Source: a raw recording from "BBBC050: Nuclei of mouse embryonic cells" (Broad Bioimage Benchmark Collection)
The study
3D fluorescence time-lapses of 15 live early mouse embryos, imaged from the fertilized egg onwards and published as a benchmark for nucleus segmentation. Eleven embryos carry H2B-mRFP1 (IX71 microscope) and four H2B-mCherry (CV1000); "train" and "test" name these two sets, not treatments.

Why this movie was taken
It is one of the H2B-mRFP1 recordings, not chosen for any event. It shows one live preimplantation embryo, with no treatment or stimulus recorded. Grey is histone H2B-mRFP1, marking chromatin, including that of any polar bodies; cell outlines are not labelled. 20x oil lens; each frame is a maximum projection of 51 planes 1.75 µm apart, so nuclei at different depths can overlap. Field 108 x 102 µm, 0.2 µm per pixel (0.8 µm raw, enlarged 4x). There are 11 frames, 8 h 20 min apart, from 0 to 83 h 20 min after imaging began (times inferred from file names and the 10 min interval); time since fertilization is unknown. Only every 50th stack is archived, so whole divisions and movements can fall between frames and single nuclei cannot be tracked reliably. Lightly smoothed, fixed contrast, gamma 0.55, brightest spots clip; no registration or bleaching correction.

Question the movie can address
Do the number, size, shape, brightness and arrangement of the labelled nuclei change over the recording, and if so how?

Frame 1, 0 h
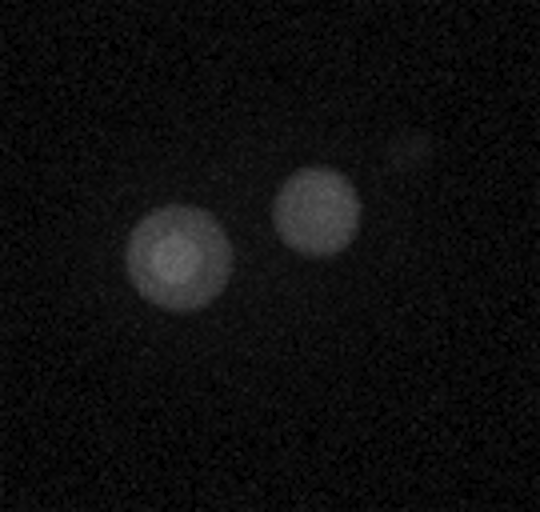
The system is a preimplantation mouse embryo, seen only through its chromatin because H2B-mRFP1 is built into nucleosomes. After fertilization, egg and sperm chromatin are normally enclosed in separate pronuclei, which enlarge, replicate their DNA and move together before the first mitosis. The egg's stored cytoplasm is then partitioned by cleavage without growth, while control passes from maternal transcripts to the embryonic genome; later come compaction and formation of the blastocyst cavity. The recording asks how nuclear number, size and arrangement change along this course.

The embryo is most likely still one cell, in interphase. Its two large round nuclei, about 21 and 17 µm across, have smooth borders and diffuse label, so their chromatin is decondensed. Their unequal size fits two pronuclei, the larger probably paternal, and the gap of roughly 10 µm in projection suggests they have not yet met. Without cell outlines, a two-cell embryo is not strictly excluded.

A faint patch beyond the smaller nucleus is probably a polar body, which would fit that pronucleus being maternal; three other embryos of this set show the same arrangement. The brighter disc, about 10 µm wide, within the larger nucleus is probably label held in or around a nucleolus precursor body. The larger pronucleus of those three embryos carries a similar disc, so a polar body overlapping by chance is unlikely. In other mouse zygotes small precursor bodies fuse into a single large one (PMC6101414), and overexpressed H2B collects in nucleoli of cultured cells (PMC6165600).

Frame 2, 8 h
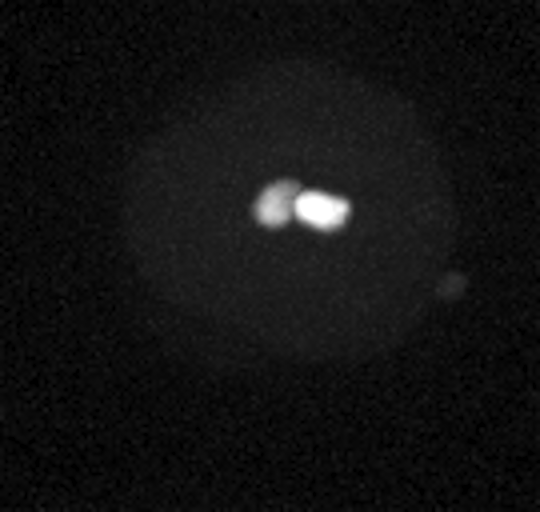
The zygote has entered its first mitosis and is most likely already separating its chromatin, in late anaphase or telophase. The two diffuse pronuclei are gone, replaced by two compact, smooth-edged masses, about 8 by 7 and 10 by 7 µm, whose centres lie about 9 µm apart in projection. Prometaphase chromatin would be expected to form a broader tangle with projecting arms, as in another zygote of this set, whereas a late sister pair in a third embryo has this size and smoothness. One mass is dimmer, as expected if the division axis is tilted and that set lies deeper; the comparison pair is just as unequal.

Separate parental chromosome sets before anaphase are not excluded by one frame. In mouse zygotes, other work shows each genome first assembling its own spindle before the two align and segregate in parallel (PMC8563290).

Faint H2B-mRFP1 also fills the cytoplasm, probably unincorporated histone released when the nuclear envelopes broke down. It outlines a rounded body about 60–65 µm wide, with a dimmer crescent emerging from beneath one side. That crescent may be a second daughter cell overlapping in depth, so cytokinesis may be under way. Two pronuclei giving one division supports the one-cell reading at 0 h.

Condensation packs label tightly, explaining much of the brightening; newly made H2B-mRFP1 may add to it. The small, faint body at the cell edge is probably a polar body.

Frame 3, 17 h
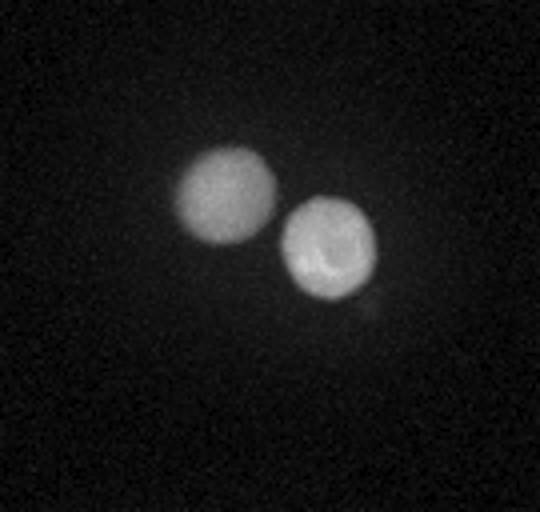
The embryo has most likely completed its first cleavage and is now two cells in interphase. The condensed clumps have given way to two smooth, round nuclei, each about 20 µm across and nearly equal in size, as expected of sister nuclei sharing both parental genomes. Their large size and spread label suggest that envelopes re-formed hours ago. The faint label that filled the cytoplasm has largely gone, probably because the new nuclei re-imported free histone.

The nuclei lie only about 3 µm apart in projection, and one is blurrier and dimmer, so the division axis is probably tilted in depth, with the two cells partly stacked. Without cell outlines, failed cytokinesis leaving a binucleate cell is not excluded.

In the sharper nucleus, brighter chromatin partly borders a dim rounded region, probably a nucleolus precursor body edged by heterochromatin. If the bright disc at 0 h was such a body, it no longer holds extra label. In other mouse embryos, major genome activation occurs at the two-cell stage; this marker cannot show it.

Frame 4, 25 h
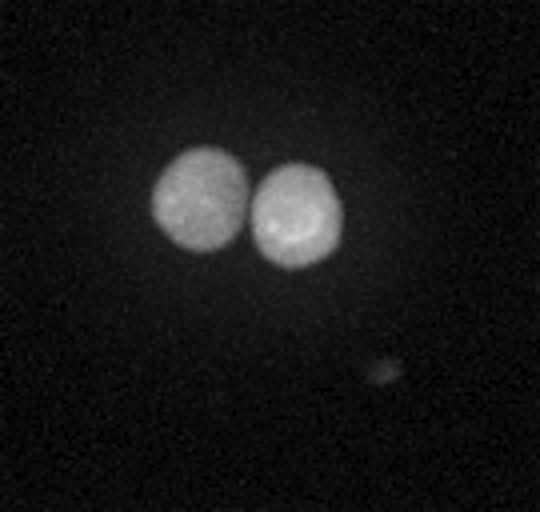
The embryo has remained at two nuclei for the whole interval, most likely as a two-cell embryo in a long interphase. Both nuclei still have smooth borders, spread chromatin and a width of about 18–21 µm, so neither has begun condensing for the next mitosis. The first mitosis was seen about 17 h earlier. In other mouse embryos the second cell cycle lasts roughly 20 h and is mostly G2, so DNA replication is probably finished, though a maximum projection cannot measure DNA content.

The chromatin is patchier: the dimmer nucleus now shows small bright patches, and its sister a compact spot beside a curved band. These may be heterochromatin regrouping around nucleolus precursor bodies, but turning of the nuclei or better focus could produce the same change.

The nuclei now almost touch in projection and are more equally sharp. This closeness does not by itself point to a binucleate cell: another embryo of this set has nuclei equally close at this time and goes on to cleave, so two cells partly stacked in depth remain likelier. The faint distant body is probably a polar body. Its shift and that of the nuclei may reflect embryo rotation or drift.

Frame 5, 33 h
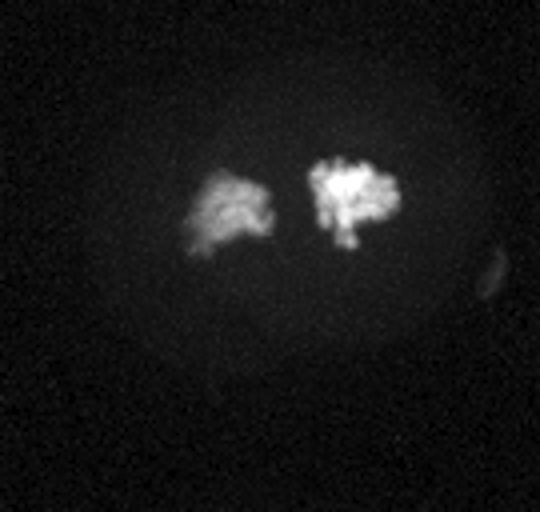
Both nuclei have entered the second mitosis, about 25 h after the first was seen. The smooth nuclei have given way to ragged masses of condensed chromatin, each about 16–18 µm across, with lobes and short projections that are probably chromosome arms. Their irregular outlines best fit prometaphase, with chromosomes captured by microtubules but not yet aligned; obliquely viewed metaphase plates are possible. Matched, separating anaphase sets are not apparent.

Faint label again spreads through the surrounding cytoplasm, probably free H2B-mRFP1 released at nuclear envelope breakdown, as in the zygote. It spans more than 80 µm and outlines two offset rounded lobes, a brighter one around the sharper mass and a dimmer one extending beyond the other. Two partly overlapping blastomeres explain this best, so a single binucleate cell is now unlikely.

The near-synchrony fits sister cells sharing a cycle history. The brighter, sharper mass may be slightly ahead, though depth, orientation or label content could explain the difference. The faint crescent at the embryo's edge is probably the polar body, displaced by rotation or drift.

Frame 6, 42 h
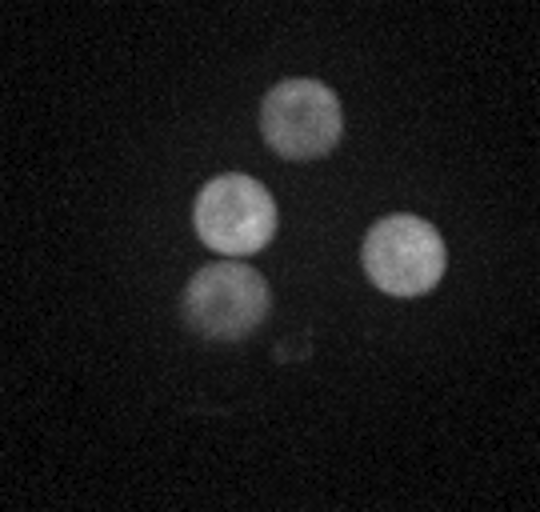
Both blastomeres have completed the second mitosis, and the embryo is now most likely at the four-cell stage in interphase. The two ragged chromosome masses have been replaced by four smooth, round nuclei with spread chromatin, so anaphase and envelope re-formation took place between frames. All four are about 17 µm wide, against roughly 20 µm at the two-cell stage. If spherical, each has a little over half the former volume, as expected if nuclei scale with cells that divide without growing.

Free H2B-mRFP1 has again largely left the cytoplasm, probably re-imported into the nuclei. Dim patches inside several nuclei may be nucleoli.

Two nuclei are dimmer, and one of these is blurred, so they probably lie at a different depth, as in a compact, roughly tetrahedral embryo. The wide spacing favours separate blastomeres, though two nuclei touch in projection and cell boundaries remain unseen. Sister pairs cannot be assigned. The faint body beside the nuclei is probably a polar body; the fainter streak farther out may be another.

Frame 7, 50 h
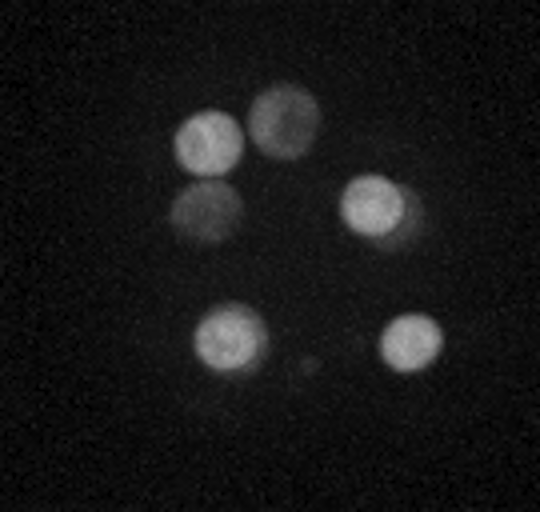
The embryo has completed its third round of mitosis and has most likely reached the eight-cell stage. Eight rounded interphase nuclei are now present: four sharp and bright, and four dimmer and blurrier, two of which are partly hidden behind bright ones. All four mother nuclei therefore appear to have divided and re-formed envelopes within 8 h 20 min, and no condensed chromosomes remain; whether they divided together or hours apart fell between frames. This comes about 17 h after the second mitosis was seen, so the cycle was shorter than the roughly 25 h between the first two, as in other mouse embryos.

The nuclei have shrunk from about 17 to 12–14 µm wide, roughly half the volume if spherical, so they are probably still scaling with cells that divide without growing.

The bright and dim sets suggest two depth layers, with light lost from the deeper one rather than less histone there. Compaction normally begins at this stage, but it cannot be judged without cell outlines. The faint body between the lower nuclei is probably a polar body.

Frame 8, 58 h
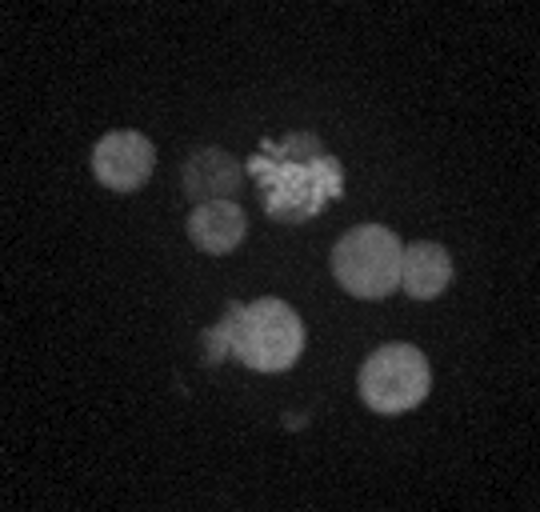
The embryo has entered its fourth round of cleavage, and its blastomeres are no longer in step. One cell is plainly in mitosis, probably prometaphase, with its chromatin condensed into a tangle about 19 µm wide and projecting chromosome arms. A dimmer, ragged mass beside a lower nucleus may be a second mitotic figure at another depth.

Three smooth nuclei are about 14–15 µm wide, larger than the 12–14 µm at 50 h. These are probably undivided eight-cell nuclei that have grown through interphase. At least two others are only about 10–11.5 µm wide, probably newly formed daughters. Ten or eleven chromatin masses can be counted, because dim label shows on both sides of the tangle, about 18 µm from edge to edge, and could be one blurred deep nucleus or two. That fits two or three of the eight cells having divided, though overlap makes the count uncertain.

In other mouse embryos, this cleavage places the first cells inside; without outlines, that cannot be judged here. Interphase nuclei are generally dimmer than before, possibly from histone dilution, depth or bleaching. The changed layout suggests rotation or rearrangement as well as division.

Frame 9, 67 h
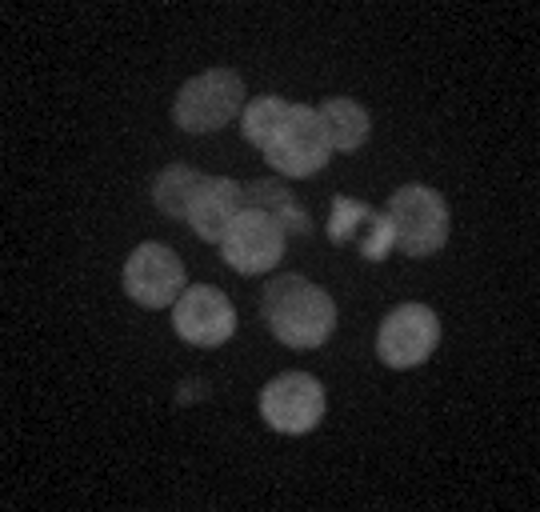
The embryo has nearly or fully completed its fourth round of cleavage and is now around the 16-cell stage. About 15 interphase nuclei can be counted, with overlap making the total uncertain by one or two, and one further cell is dividing. That cell is in anaphase: two compact, roughly parallel chromatin plates lie with their centres about 8–9 µm apart in projection, so its spindle is separating sister chromatids. It could be a late eight-cell blastomere or an early entrant to the fifth round; the count cannot decide.

Most nuclei are about 12–13 µm wide, larger than the probable new daughters at 58 h (10–11.5 µm) and smaller than the presumed undivided nuclei (14–15 µm), consistent with growth through interphase. The prometaphase tangle is gone, its cell presumably divided. A small brighter patch beside a dim, deep nucleus may be another mitotic figure.

In other mouse embryos, inner and outer cells at this stage begin to diverge in fate. Projection hides which nuclei are inside, and no cavity can be inferred.

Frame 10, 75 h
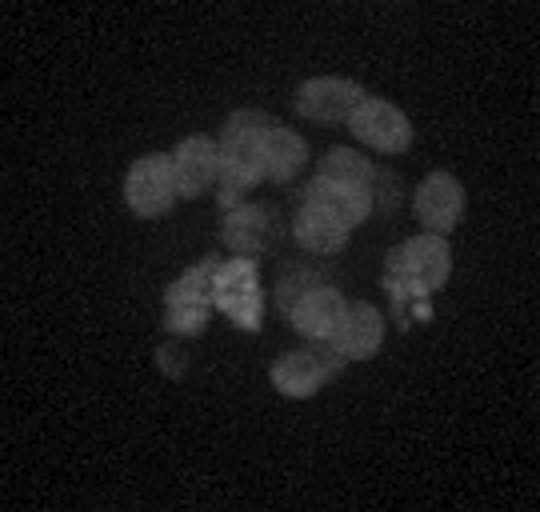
The embryo has entered its fifth round of cleavage and is passing from about 16 cells toward 32, still out of step. About 20–22 chromatin masses can now be counted against roughly 16 before, although overlap makes the total uncertain, so several cells have probably divided. Two neighbouring cells are in mitosis, most likely late prophase or prometaphase. Their chromatin is patchy and ragged, and the brighter mass is about 10 by 14 µm, too broad for an anaphase plate. The anaphase pair seen at 67 h is gone, presumably re-formed into daughter nuclei.

Many interphase nuclei are about 10–12 µm across, so nuclear shrinkage probably continues. Several peripheral nuclei are oval, which fits flattening outer cells but could also reflect orientation.

Beside one nucleus, granular chromatin borders a compact bright body about 4 µm wide. It could be another mitotic cell with stray chromosomes, or dying-cell fragments.

The nuclei still span about 70 µm, giving no sign of blastocyst expansion, and gaps between them do not establish a cavity.

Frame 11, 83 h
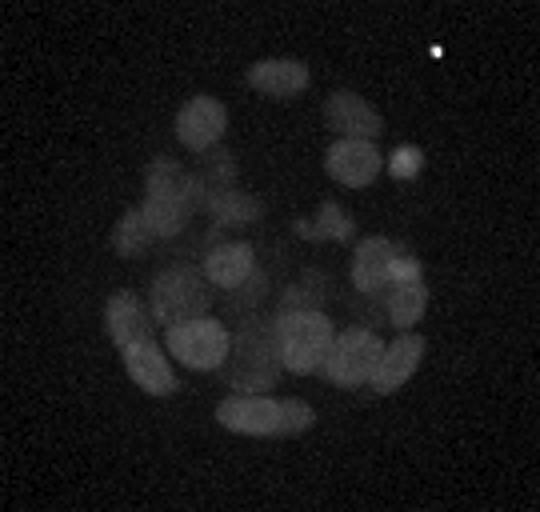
The embryo has carried its fifth round of cleavage further and is now approaching 32 cells. Roughly 25–28 chromatin masses can be counted, against 20–22 at 75 h, with deep, overlapping nuclei making the total uncertain. The two ragged mitotic masses are gone, presumably divided. No mitosis is certain now, but one dim, angular mass with a small side lobe, near the embryo's middle in projection, could be a deep mitotic figure or a nucleus breaking up.

Several outer nuclei are now clearly oval, about 12 by 8 µm, with long axes along the embryo's edge. This strengthens the case for flattening outer cells, probably becoming trophectoderm, although no fate marker is present.

The nuclei now span about 64 by 76 µm, little more than before, and a nucleus-poor region about 20 µm wide lies beneath the outermost ones. Other mouse embryos begin cavitating around this stage, and another embryo of this set has by this time a far wider nucleus-free centre ringed by flattened nuclei. The region here could be an early cavity, but rotation or cytoplasm without visible nuclei could look the same.

Two compact, brighter bodies about 4–6 µm wide could be pyknotic nuclei, polar bodies or late mitotic chromatin. One may be the bright body seen at 75 h, but continuity cannot be shown.

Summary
The preimplantation embryo divides its stored egg cytoplasm into smaller cells without growth. At each early mitosis chromatin condenses and free histone probably spills into the cytoplasm; it then returns to re-formed nuclei. At 0 h the embryo was most likely a zygote with two unequal pronuclei. At 8 h it was in first mitosis, probably separating its chromatin along a tilted axis, and it had two sister nuclei at 17 and 25 h. Both were in the second mitosis at 33 h, in what look like two overlapping cells, leaving four nuclei by 42 h and eight by 50 h. Divisions then were visibly out of step: at 58 h one cell was in mitosis, while nuclear sizes suggested that some others had already divided. About 16 cells were present at 67 h, one in anaphase, and about 20–22 chromatin masses at 75 h. By 83 h the embryo had roughly 25–28, with several outer nuclei oval along its edge. Outer cells are probably flattening toward trophectoderm, but neither fate nor a cavity is established.

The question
Yes, all five properties change, but the movie answers only partly. Number is clear through 50 h (two, two, four, eight), then approximate because nuclei overlap. Size falls from about 20 µm at 17 h to 17 µm at 42 h, 12–14 µm at 50 h and often 10–12 µm at 75 h, with probable growth within cycles. Shape alternates between round interphase nuclei and condensed mitotic chromatin (8, 33, 58, 67, 75 h); oval outer nuclei are clearest at 83 h. Nuclear brightness rises from 0 to 25 h and is much lower by 83 h, but expression, dilution, bleaching and depth cannot be separated. Nuclei spread from a close pair to a roughly 70 µm cluster; individual paths are unknown.

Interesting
1. Total nuclear volume may rise after the eight-cell stage. Assuming spheres, it changes little from four to eight cells, yet nuclei at 67 h are nearly as wide as at 50 h despite doubled number. The nuclear share of the embryo may be growing, as the nuclear-to-cell volume ratio does through preimplantation development in other mouse embryos (PMC4913252). Confidence is low for a step at this stage, because cycle phase differs. Test: segment the 3D stacks with a membrane marker and compare matched phases.

2. Asynchrony first becomes visible between 50 and 58 h, although smaller lags could have fallen between earlier frames; other embryos of this set already show them around 33–42 h. Cells may inherit different cycle lengths, or small differences may accumulate. Confidence is high for asynchrony, low for its onset and cause. Test: trace lineages in the full 10 min recording, adding a membrane marker to relate timing to position.

3. Two compact bodies brighter than most nuclei, about 4–6 µm wide, lie among or beside outer nuclei at 83 h. They could be dying cells, which other mouse embryos eliminate, or polar bodies or mitotic chromatin. Confidence in death is low. Test: trace them back through intervening stacks and stain for cleaved caspase-3 and TUNEL.

